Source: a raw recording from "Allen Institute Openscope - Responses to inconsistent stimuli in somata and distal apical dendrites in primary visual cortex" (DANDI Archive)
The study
Mice were habituated to head-fixation on a running disc and to consistent visual sequences (Gabor images, squares flowing one way). Inconsistent events were then introduced over several sessions during two-photon imaging of pyramidal neurons in primary visual cortex, in one of four planes: cell bodies or distal apical dendrites of layer 2/3 or layer 5.

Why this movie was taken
It is one of many recordings, not chosen for what it shows, and may be uneventful. Awake male mouse 433458 (Rbp4-Cre_KL100;Camk2a-tTA;Ai93, 107 days old); layer 5 cell bodies, 375 µm deep. One greyscale panel: GCaMP6f, brighter when calcium rises with activity. Squares flow leftward (temporal to nasal) at 50 degrees/s throughout; 25% reverse direction from 14.4 to 17.4 s. The mouse runs throughout (2 s means 11 to 34 cm/s); pupil diameter is 0.54 to 0.59 mm. The clip covers 0 to 47.58 s in 160 frames, about 0.3 s apart, each averaging 9 raw frames, so faster changes are blurred. Pixels are 0.781 µm (field about 390 µm). Authors' motion correction, edges cropped, light smoothing, fixed contrast, gamma 0.8; no bleaching correction; orientation may be rotated or mirrored.

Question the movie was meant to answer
Does fluorescence of layer 5 cell bodies change during the flowing squares, and does it differ, if at all, around the inconsistent flow?

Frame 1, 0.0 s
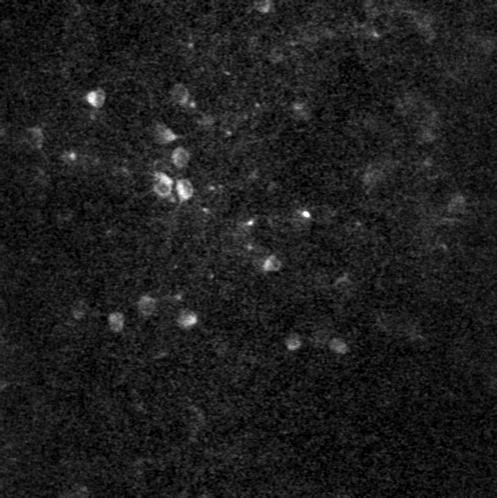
Layer 5 pyramidal neurons are a main output of primary visual cortex. Their cell bodies and basal dendrites collect local and feedforward input, while apical dendrites climb to layer 1, where feedback from higher areas arrives. Rbp4-Cre confines GCaMP6f largely to these cells. When one fires, calcium enters through voltage-gated channels and binds the sensor, so fluorescence jumps within tens of milliseconds and decays over several hundred; in other V1 work, running also raises the gain of many such cells. The experiment asks whether neurons used to squares flowing one way respond differently when a quarter reverse at 14.4 s, as a prediction-error signal might.

At the start, the mouse is running and the flow is consistent. Roughly fifteen to twenty somata, about 15 µm across, stand out from a dim background. Several are rings around a darker nucleus, notably in the tight cluster of neighbours, as expected for a sensor kept out of the nucleus and for healthy cells. The small bright spots between somata are probably apical dendrites of deeper cells, cut crosswise. The brightest cells may be firing or may simply express more sensor; one frame cannot tell. Unlabelled or quiet neurons probably occupy much of the dark space.

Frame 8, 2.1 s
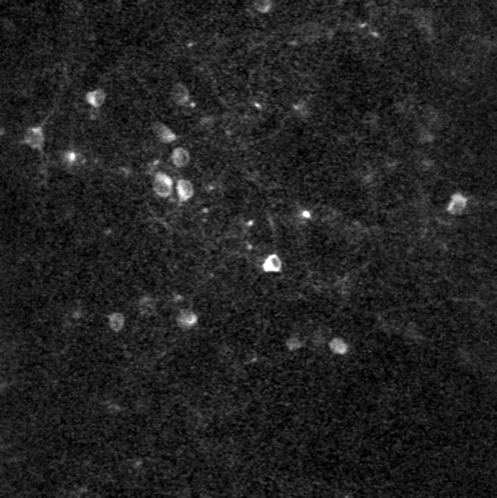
A few individual layer 5 neurons have fired, each at its own moment, rather than the population rising together. The first is a spot across the cluster from the central soma, which more than triples by 0.9 s, gains a halo and a faint neurite toward the cluster, then fades; it is probably an apical trunk above an out-of-focus soma. The soma near the centre brightened sharply between 1.5 and 1.8 s and stayed bright, and a thin process pointing toward it lit at the same time. This is probably one of its dendrites, with calcium entering as spikes spread back from the soma. One of the lower pair rose over the same period while its partner did not. A soma at one edge and its branching dendrites emerged from 1.8 s, and one near the opposite edge jumped only at 2.1 s. Such steps within one 0.3 s frame suit short spike bursts.

A small bright spot beyond the central soma faded by 1.2 s and returned by 2.1 s, as a dendrite of an out-of-plane cell might. The tight cluster stayed fairly steady, so its brightness probably reflects high expression or resting calcium, though sustained firing is possible. Flow is still consistent, so these events need no violation; visual, running-related and ongoing input cannot be separated here.

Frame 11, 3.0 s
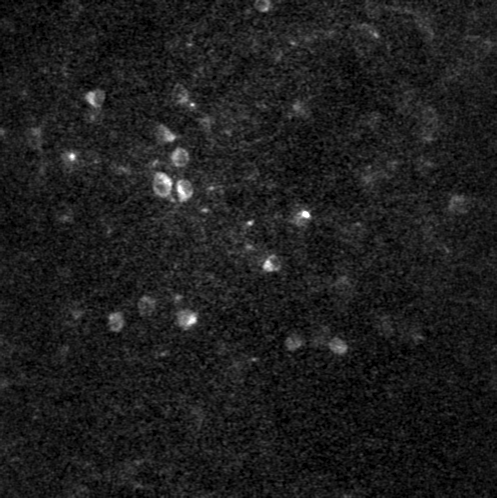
The neurons that fired earlier are now clearing calcium while a few others take their turn. The central soma dims most between 2.1 and 2.4 s, and its thin process is already lost. The soma near one edge also fades from 2.1 s, whereas the one opposite stays bright to 2.4 s and then sinks almost into background by 3.0 s. Falls over a few hundred milliseconds fit firing that stopped, with pumps and buffers lowering calcium and GCaMP6f releasing it.

At 2.4 s, the persistent bright spot beyond the central soma gains a soma-sized halo and a curved process. The process vanishes by 2.7 s while the halo lingers, probably because a thin neurite's high surface-to-volume ratio clears calcium faster. The spot therefore probably belongs to a cell partly out of focus. Elsewhere, a branched neurite flashes at 2.4 s, probably from another cell's firing.

The cluster holds steady, favouring a stable baseline. Flow remains consistent, so brief, staggered firing is this population's pre-violation pattern so far.

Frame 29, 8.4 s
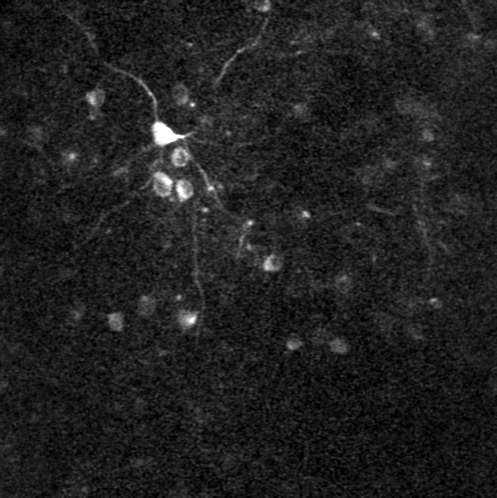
The dominant event is a strong burst in one layer 5 neuron bordering the tight cluster. Its soma is at baseline until 7.8 s, rises at 8.1 s and saturates the display by 8.4 s, while several neurites radiating from it light along 100 µm or more. Spikes probably spread back into these dendrites and opened their calcium channels; dendritic spikes may contribute, but 0.3 s averaging hides the order. The uppermost cluster neuron, right beside it, brightens briefly at 8.1 s and is already fading at 8.4 s, while the two larger cluster neurons stay level, so closeness alone does not impose shared firing. The long neurite near the opposite side also appears by 8.4 s and probably belongs to another active cell.

Earlier, one of the larger cluster neurons had its own strong burst, rising at 5.1 s and saturating at 5.4 s, and a lower soma followed at 5.7 s; both declined through 7.5 s. This cluster member therefore carries large transients on its high baseline. A star of thin branches near one edge lit alone at 3.9 s, probably dendrites of an out-of-plane cell. The bright spot beyond the central soma faded, returned at 6.6 s and faded again, suggesting repeated brief activity. Flow has not reversed, so even these large bursts need no violation.

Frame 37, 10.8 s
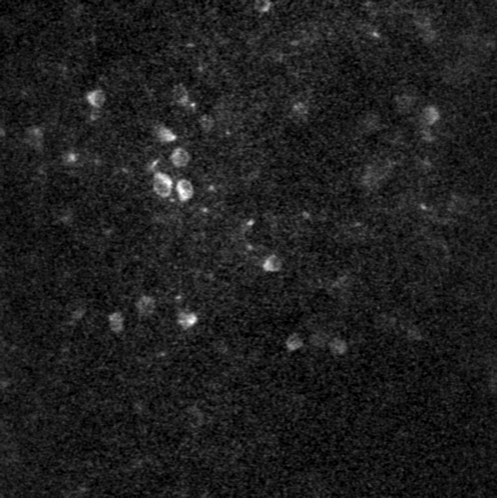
The bursting layer 5 neuron has stopped firing strongly and is clearing calcium, fastest in its neurites. Most of its long processes are lost by 8.7 s while the soma is still very bright; the soma then dims steeply by 9.3 s and more slowly to 10.8 s. This fits the earlier idea that thin branches extrude calcium quickly, though dim neurites also drop below detection sooner.

Activity passes to other cells. The central soma fires again at 8.7 s, with a thin process lit beside it and its nucleus still dark, then falls back by about 9.9 s. A soma near the far edge also appears at 8.7 s and has faded by 9.9 s, just as another on that side rises and stays visible to 10.8 s. The cluster changes little. This sequence need not mean one cell drives the next; with flow still consistent, it extends the sparse, staggered baseline against which the reversal must be judged.

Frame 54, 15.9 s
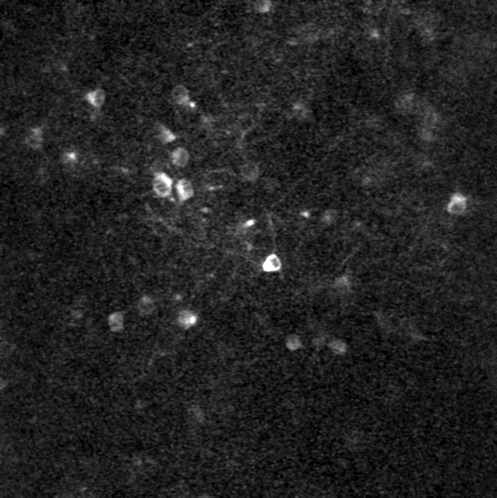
The first 1.5 s of reversed flow have brought no clear population-wide rise; layer 5 neurons still fire in small, changing subsets. The strongest somatic response after the reversal is the central soma's: it is unremarkable at 15.0 s, climbs from 15.3 s, and at 15.9 s its cytoplasm saturates the display around a dark nucleus, with a process lit above it. A soma near the far edge brightens too, one large cluster neuron rises by about 30% at 15.3 s, and a small spot beside the cluster flares at the same time. The central and edge cells were also active before the reversal, the edge cell as recently as 12.6 s, so one trial cannot separate a violation response from running-related or ongoing firing.

Comparable events came before the reversal. A neuron beyond the central soma lit with radiating dendrites at 13.2 s, dimmed, then fired again more weakly at 14.7 s, just after the reversal began. At 14.1 s, the haloed spot across the cluster flared with a branching neurite leading from it past the cluster, along the path faintly lit at 0.9 s, so this is probably its dendrite. The haloed spot beyond the central soma peaked at 12.3 s and again from 13.5 to 14.1 s, strengthening the case for repeated bursts.

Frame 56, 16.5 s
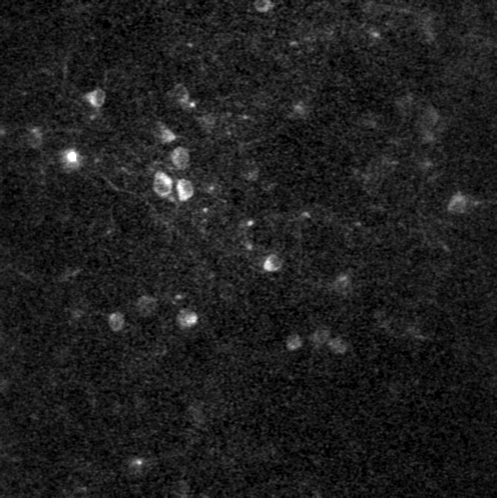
Two seconds into the reversal, activity has moved to another layer 5 neuron rather than spreading through the population. The haloed spot across the cluster changes little from 15.9 to 16.2 s, then saturates at 16.5 s, as thin, branching neurites light between it and the cluster. The same pairing at 14.1 s strengthens the case that these are its dendrites, carrying calcium from back-propagating spikes. Because that earlier flare preceded the reversal, this one need not signal a violation.

The central soma dims stepwise through 16.5 s and its process has largely gone by 16.5 s, so its burst has probably ended and calcium is being cleared. A ring-shaped soma between it and the cluster, faint from 15.6 s, peaks modestly at 16.2 s and fades again, while a compact cell far below the cluster appears at 16.2 s and persists. One large cluster neuron settles back from its small rise at 15.3 s while its neighbour rises by about 20% at 16.2 s. Any response to the reversal is therefore confined to a few cells, with small changes in the cluster.

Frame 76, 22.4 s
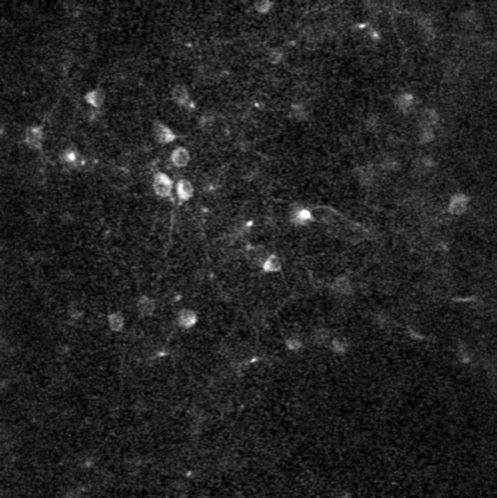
Consistent flow returns at 17.4 s with no visible population-wide rebound, and layer 5 firing stays sparse and staggered. In the last second of reversed flow, the haloed cell beyond the central soma brightens from 16.8 s and the uppermost cluster neuron doubles at 17.1 s, alone among its neighbours, then fades within a frame or two. The haloed cell dims by 18.6 s and saturates again at 22.4 s with a curved process like the one at 2.4 s. Its repeated bursts under consistent flow argue against a pure violation signal. The compact spot is probably its apical trunk crossing the plane, with the soma out of focus.

At 18.9 s, 1.5 s after flow normalised, a spot near the central soma saturates while short branches light around the cluster, probably dendrites of one or more out-of-plane cells. A dim soma below the haloed cell lights at 21.5 s with branches on both sides, probably through back-propagating spikes; most branches are lost by 22.4 s. The spot across the cluster stays bright, dips at 19.5 s, peaks again near 20.0 s, then declines by 22.4 s.

At 22.4 s several edge somata and scattered neurites brighten together, including a process below the cluster. Shared running or arousal input seems as plausible as a delayed visual effect.

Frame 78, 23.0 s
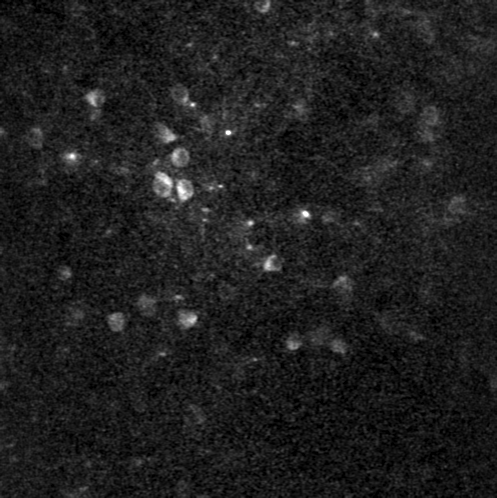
The shared brightening at 22.4 s was brief, and layer 5 activity breaks up again into individual cells. The edge somata dim by 22.7 s and further by 23.0 s, while most scattered neurites, including the one below the cluster, fade or vanish. The cluster stays bright, so a slight focus shift is unlikely to explain all of this. The haloed cell loses its curved process by 22.7 s while its trunk stays saturated, then trunk and halo dim, again with thin branches clearing first.

The dim soma below it, active at 21.5 s, brightens again at 22.7 s with a process reaching toward the central soma. By 23.0 s the process is lost but the soma remains, which suggests a second short burst rather than one long decay. A compact spot beyond the cluster appears at 22.7 s and strengthens at 23.0 s without a visible soma, probably the apical dendrite of a deeper firing cell. Flow is unchanged throughout, so ongoing or running-related input can start and end such events.

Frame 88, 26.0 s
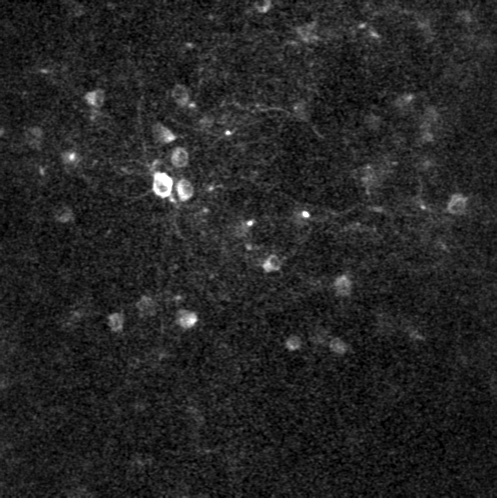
Two layer 5 neurons burst in turn, 7.5 s or more after consistent flow resumed. The soma below the haloed cell is faint at 24.5 s, then by 25.1 s it lights with a thick, tapering process toward the central soma and finer branches on its other side. Calcium probably enters these dendrites as spikes spread back. They remain lit at 25.4 s, but by 26.0 s only a dim soma remains, so this is at least its third transient under normal flow.

One cluster neuron, near baseline at 25.4 s, then saturates around a dark nucleus by 26.0 s with neurites radiating from it. Its touching neighbour stays level, again arguing against spread by proximity. The far-edge soma and long neurites elsewhere also brighten by 26.0 s, so several cells may share input, perhaps running-related.

The haloed cell's trunk peaks near 24.5 s, dims and returns at 26.0 s, consistent with repeated bursts. None of this needs a violation.

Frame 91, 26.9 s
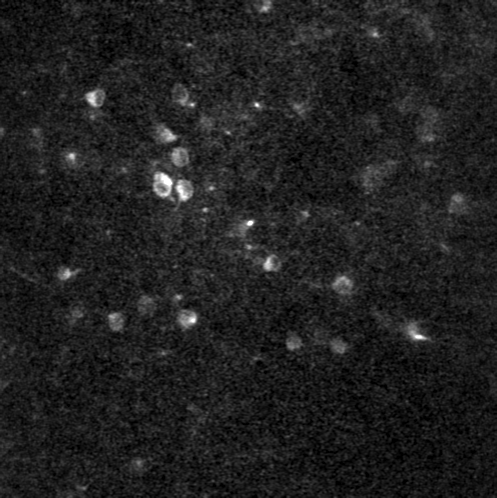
The cells that fired together at 26.0 s now separate in time, and others take over, so any shared input was brief and each neuron follows its own spike timing. The bursting cluster neuron loses its radiating neurites by 26.3 s, while its soma is still near its peak then and dims more gradually to 26.9 s. The far-edge soma peaks later, at 26.3 s, then falls almost to baseline; a short process beside it goes dark by 26.6 s. The compact, teardrop-shaped soma across the cluster rises at 26.3 s and eases after 26.6 s. The haloed cell's trunk fades steadily.

The soma below the haloed cell brightens modestly at 26.6 s with faint processes on both sides, one again toward the central soma, suggesting another, weaker burst. Beyond it, a wedge-shaped structure climbs from 26.0 s, saturates by 26.6 s and stays bright. It is probably a thick dendrite joining a soma just out of focus, its sustained signal suggesting continued firing. At 26.9 s a small soma below the cluster, only faint at 23.0 and 24.8 s, lights with a short process. Nine seconds after normal flow returned, this staggered turnover looks like ongoing activity.

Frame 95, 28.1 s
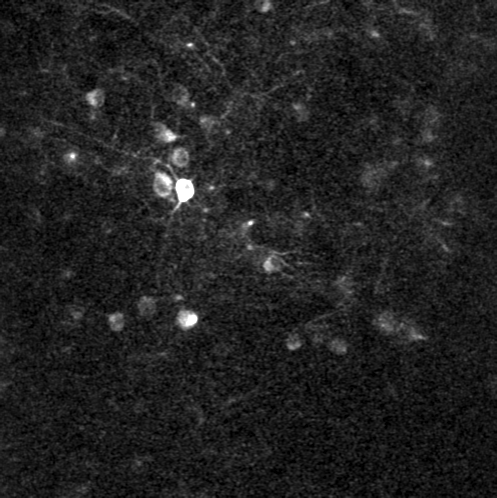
A burst in the other large cluster neuron takes over at 28.1 s. The cell is near baseline to 27.5 s, begins to rise at 27.8 s, then saturates at 28.1 s, nearly filling its dark nucleus, with thick proximal and thin distal neurites extending about 100 µm. This is the neuron that burst at 5.4 s, so strong bursts recur in it under consistent flow. The soma-to-neurite pattern fits spikes back-propagating and opening dendritic calcium channels. Its touching neighbour does not rise, so the input or excitability driving the burst is cell-specific.

Neurites far from the burster also light, so other cells probably fire too. The central soma gains a fan of fine processes without brightening itself; if these are its own, thin dendrites may be reporting the onset first, but another cell could own them. A compact soma below the cluster climbs over about 0.6 s to saturation.

Meanwhile the soma below the haloed cell fades steadily, the small soma seen at 26.9 s is nearly lost, and the wedge dims, so its sustained firing has ended. A diffuse soma beside the wedge brightens at 28.1 s. Flow has been consistent for over 10 s, so this partial synchrony needs no violation; running or arousal remains plausible.

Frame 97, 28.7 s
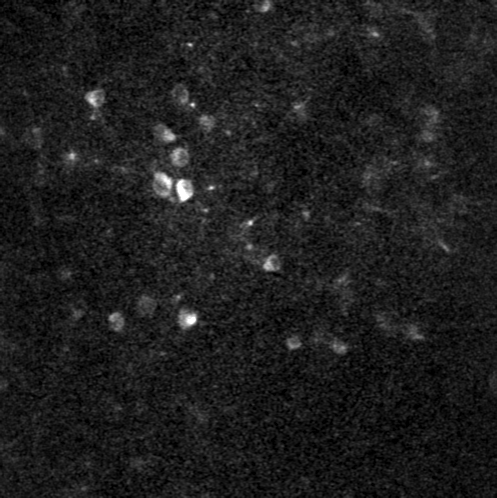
The cluster neuron's burst is over, and the partly synchronous firing at 28.1 s breaks up within about 0.3 s. By 28.4 s the cell's long neurites have almost all vanished, while its soma stays bright and dims further by 28.7 s, again with thin branches clearing first. Its dark nucleus reappears as the cytoplasm dims, so the earlier filling was probably bright cytoplasm above and below it rather than sensor entering the nucleus. Its touching neighbour still does not follow.

The fan beside the central soma is gone by 28.4 s and the soma never rises, which weakens my suggestion that its own dendrites were reporting onset; the fan more probably belongs to another cell. Two somata, one just beyond the cluster and one near the far edge, brighten at 28.4 s and ease by 28.7 s, as brief firing would. The compact cell below the cluster and the diffuse soma by the wedge decline. With flow unchanged, any shared drive was short-lived.

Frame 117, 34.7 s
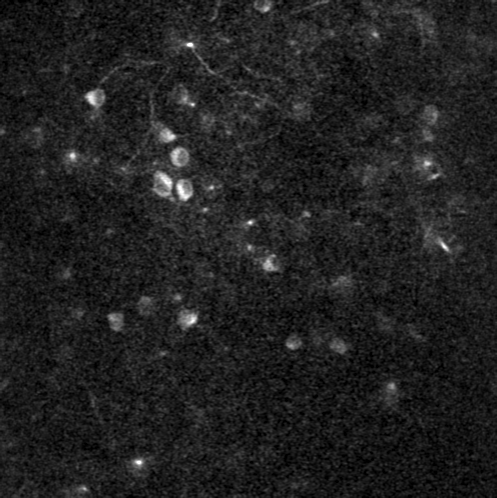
Layer 5 activity is sparse for about six seconds, then several cells light together at 34.7 s. The recently bursting cluster neuron keeps clearing calcium toward its high baseline. A soma near the lower edge lights with an ascending process at 29.6 s, and a ring-shaped one near the far edge from 30.2 s. The central soma fires again at 30.5 s, with its thin process lit above it and its nucleus dark, more weakly than during the reversal but along the same pattern; 13 s into restored flow, this shows the cell needs no violation. At 31.7 s a far-side neuron saturates with faint processes, then is well on its way back to baseline by 32.6 s, so its firing was short. The haloed cell's trunk flares around 32.3 to 32.6 s and fades by 33.8 s, another of its repeated bursts.

At 34.7 s a small spot beyond the cluster saturates, and thin neurites extend to either side, one roughly 80 µm. Nearby somata rise little, so these are probably oblique dendrites of a deeper cell whose trunk crosses here, invaded by back-propagating spikes. Distant spots and short processes also brighten, so several cells may share input, though chance overlap is possible. Flow normalised 17 s earlier, so the reversal is an unlikely cause.

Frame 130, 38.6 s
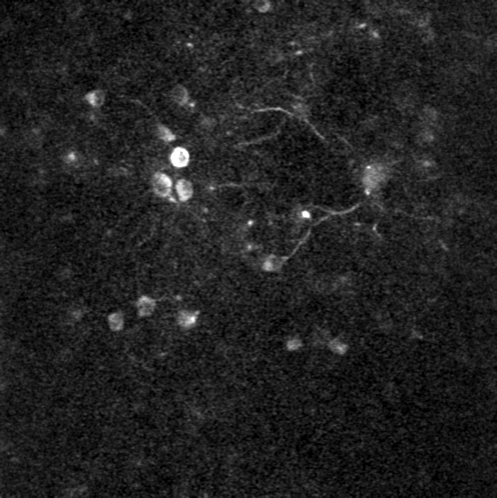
Layer 5 firing returns to single cells and pairs after the shared event at 34.7 s, then several neurons burst between 38.3 and 38.6 s. By 35.3 s the earlier long neurites are lost, so that drive was brief. A dendrite segment between the cluster and the haloed spot across it saturates at 35.6 to 35.9 s without a matching soma. At 36.2 s two separated cells burst in the same frame: the compact, teardrop-shaped soma across the cluster and a soma below the cluster both saturate with neurites leaving them, and both are dimming by 36.5 s. A dim soma beyond the central one lights at 36.5 s with a process facing it. One of a lower pair rises at 37.4 s without its partner.

Faint branches appear at 38.3 s, and at 38.6 s the diffuse soma they belong to brightens with branches spreading up to about 100 µm, probably its dendrites invaded by back-propagating spikes, although its body lies partly out of focus. One branch reaches the central soma, which does not rise, supporting the view that processes beside it can belong to other cells. The uppermost cluster neuron saturates while its neighbours stay level, the haloed cell's trunk rises, and a lower soma peaks slightly earlier, at 38.3 s. With flow consistent for 21 s, shared running or ongoing input remains the likelier cause.

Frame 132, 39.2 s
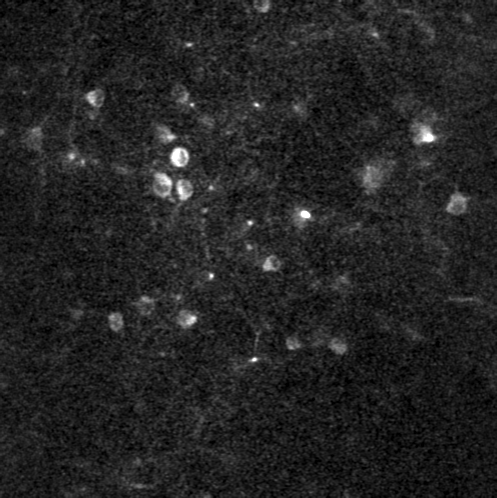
The group of layer 5 neurons that burst together at 38.6 s is winding down at different rates while other cells start, so the shared drive was again brief. The diffuse soma's branch toward the central soma is lost by 38.9 s, while the thicker stretch nearer the body survives one frame longer. By 39.2 s all its branches and the bright points at their bases have gone, leaving a dimmer soma. This is the order expected if thin branches clear calcium sooner. The uppermost cluster neuron stays saturated to 38.9 s, then eases as its dark nucleus shows more clearly.

A soma beyond the diffuse one rises at 38.9 s and saturates on one side at 39.2 s, perhaps where a thick dendrite leaves. Only at 39.2 s does a ring-shaped soma near that edge light, with a short process. A bright spot below the central soma flares with a thin process and no visible soma, probably a dendrite of an out-of-plane cell. Flow is unchanged, so ongoing or running-related input suffices.

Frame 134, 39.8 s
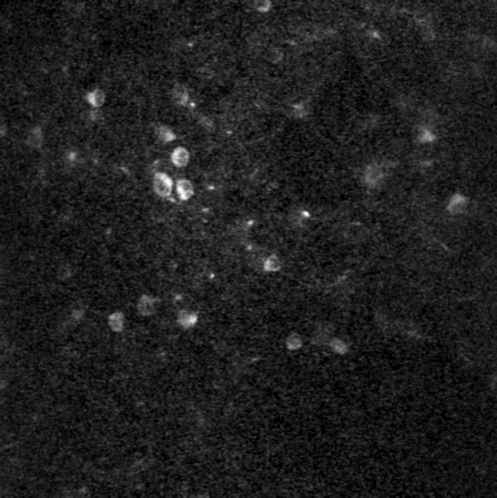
Layer 5 firing is subsiding, and nearly all the cells active at 39.2 s are now clearing calcium. The soma beyond the diffuse one loses its saturated side by 39.5 s, leaving a dim, more even body by 39.8 s. That hot side falls faster than the rest, as it would if it were a dendrite base, though an overlapping dendrite of another cell remains possible. The haloed cell's trunk and the uppermost cluster neuron also decline. The out-of-plane dendrite below the central soma loses its thin process by 39.5 s, before its bright spot fades.

A few cells still fire briefly. The ring-shaped far-edge soma peaks at 39.5 s, while a small soma near the upper edge appears then and is almost lost by 39.8 s. A compact spot below the cluster flares with a faint process and also fades, probably an out-of-plane dendrite. The other two cluster neurons stay bright, arguing against focus loss. Flow is unchanged, so this lull needs no visual trigger.

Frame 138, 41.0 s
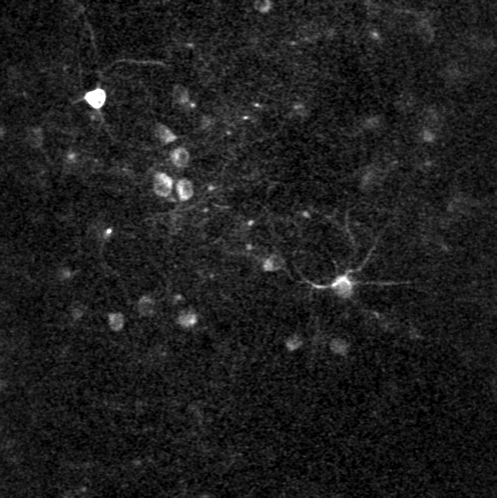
The lull ends as two widely separated layer 5 neurons burst almost together. The soma below the haloed cell, barely detectable at 40.4 s, lights faintly at 40.7 s with its process toward the central soma, then by 41.0 s shows curved dendrites extending roughly 50 µm in several directions. Its dendrite bases outshine the cell body, as they did when it burst at 13.2 and 25.1 s, probably because calcium rises faster there than in the larger soma, though the focal plane could contribute. The compact, teardrop-shaped cell across the cluster brightens at 40.7 s and saturates by 41.0 s with neurites radiating directly from it, its second strong burst after 36.2 s. The haloed spot nearby stays dim, so these are two separate cells and the spray at 14.1 s was not this one's.

Cluster somata do not rise despite fine neurites lighting beneath them, so those probably belong to other cells. A spot below the cluster and small spots elsewhere brighten too. The haloed cell's trunk instead peaks at 40.1 to 40.4 s, then fades, so any shared input recruits cells selectively. Both bursting cells have fired before, and flow is unchanged.

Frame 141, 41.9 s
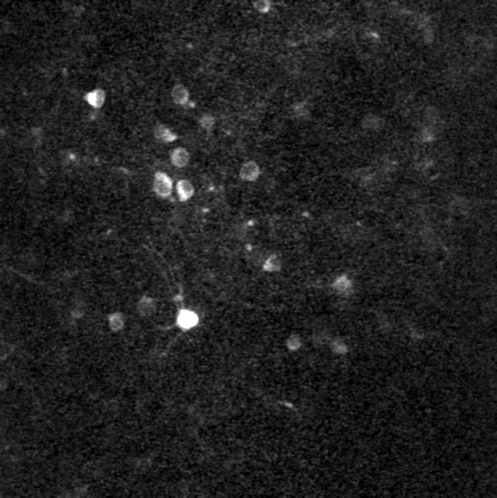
The paired burst ends within about 0.3 s, and two other layer 5 neurons take over. The compact cell across the cluster loses its radiating neurites by 41.3 s, while its soma dims gradually and a darker nucleus emerges. The soma below the haloed cell keeps only proximal stubs at 41.3 s and is a dim body by 41.9 s. Its dendrite bases lose their excess brightness as it fades, favouring faster dendritic calcium over focal plane as the reason they outshone the soma.

A soma below the cluster, unremarkable at 41.3 s, saturates at 41.6 s with thin processes climbing toward the cluster and others below. Some remain faintly lit at 41.9 s, longer than in the earlier pair, so firing probably continued. The ring-shaped soma between the cluster and the central soma also appears at 41.6 s and persists, without visible dendrites, suggesting fewer spikes. Cluster and central somata stay level. With flow unchanged, this is again ongoing, cell-selective activity.

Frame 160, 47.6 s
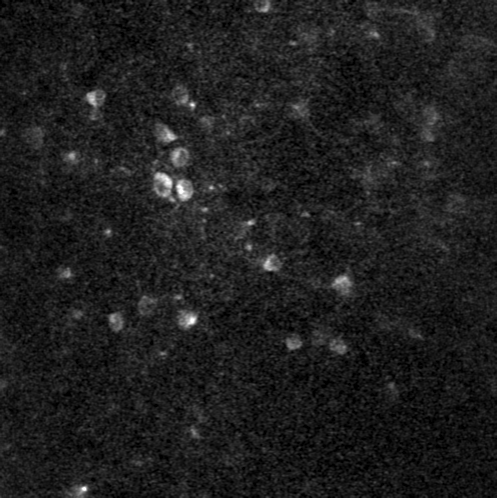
Layer 5 firing stays sparse to the end, mostly single cells or dendrites in turn. The soma below the cluster has lost its processes by 42.8 s, then dims over several seconds with small rebounds to a modest body bright on one side, as calcium clears after a strong burst. The ring-shaped soma is nearly lost by 42.8 s, consistent with few spikes.

The neuron bordering the cluster, the 8.4 s burster, fires again more weakly at 42.2 s. The haloed spot across the cluster then saturates at 42.5 to 42.8 s, with the same branching neurite that lit at 14.1 s, and flares again near 45.2 s, supporting one repeatedly bursting out-of-focus cell. The haloed cell beyond the central soma peaks at 42.8 s and again at 44.9 to 45.8 s. A spot beside the cluster flares at 45.5 s and a far-edge soma at 45.8 s. The soma below that haloed cell, near background at 46.4 s, bursts at 47.0 s with the curved dendrites seen at 41.0 s; by 47.6 s they are largely lost and the body is dimming.

Overall, layer 5 fluorescence changes often, but similar bursts occur before, during and long after the reversal. One reversal shows no population-wide response, though it cannot exclude responses in individual cells.

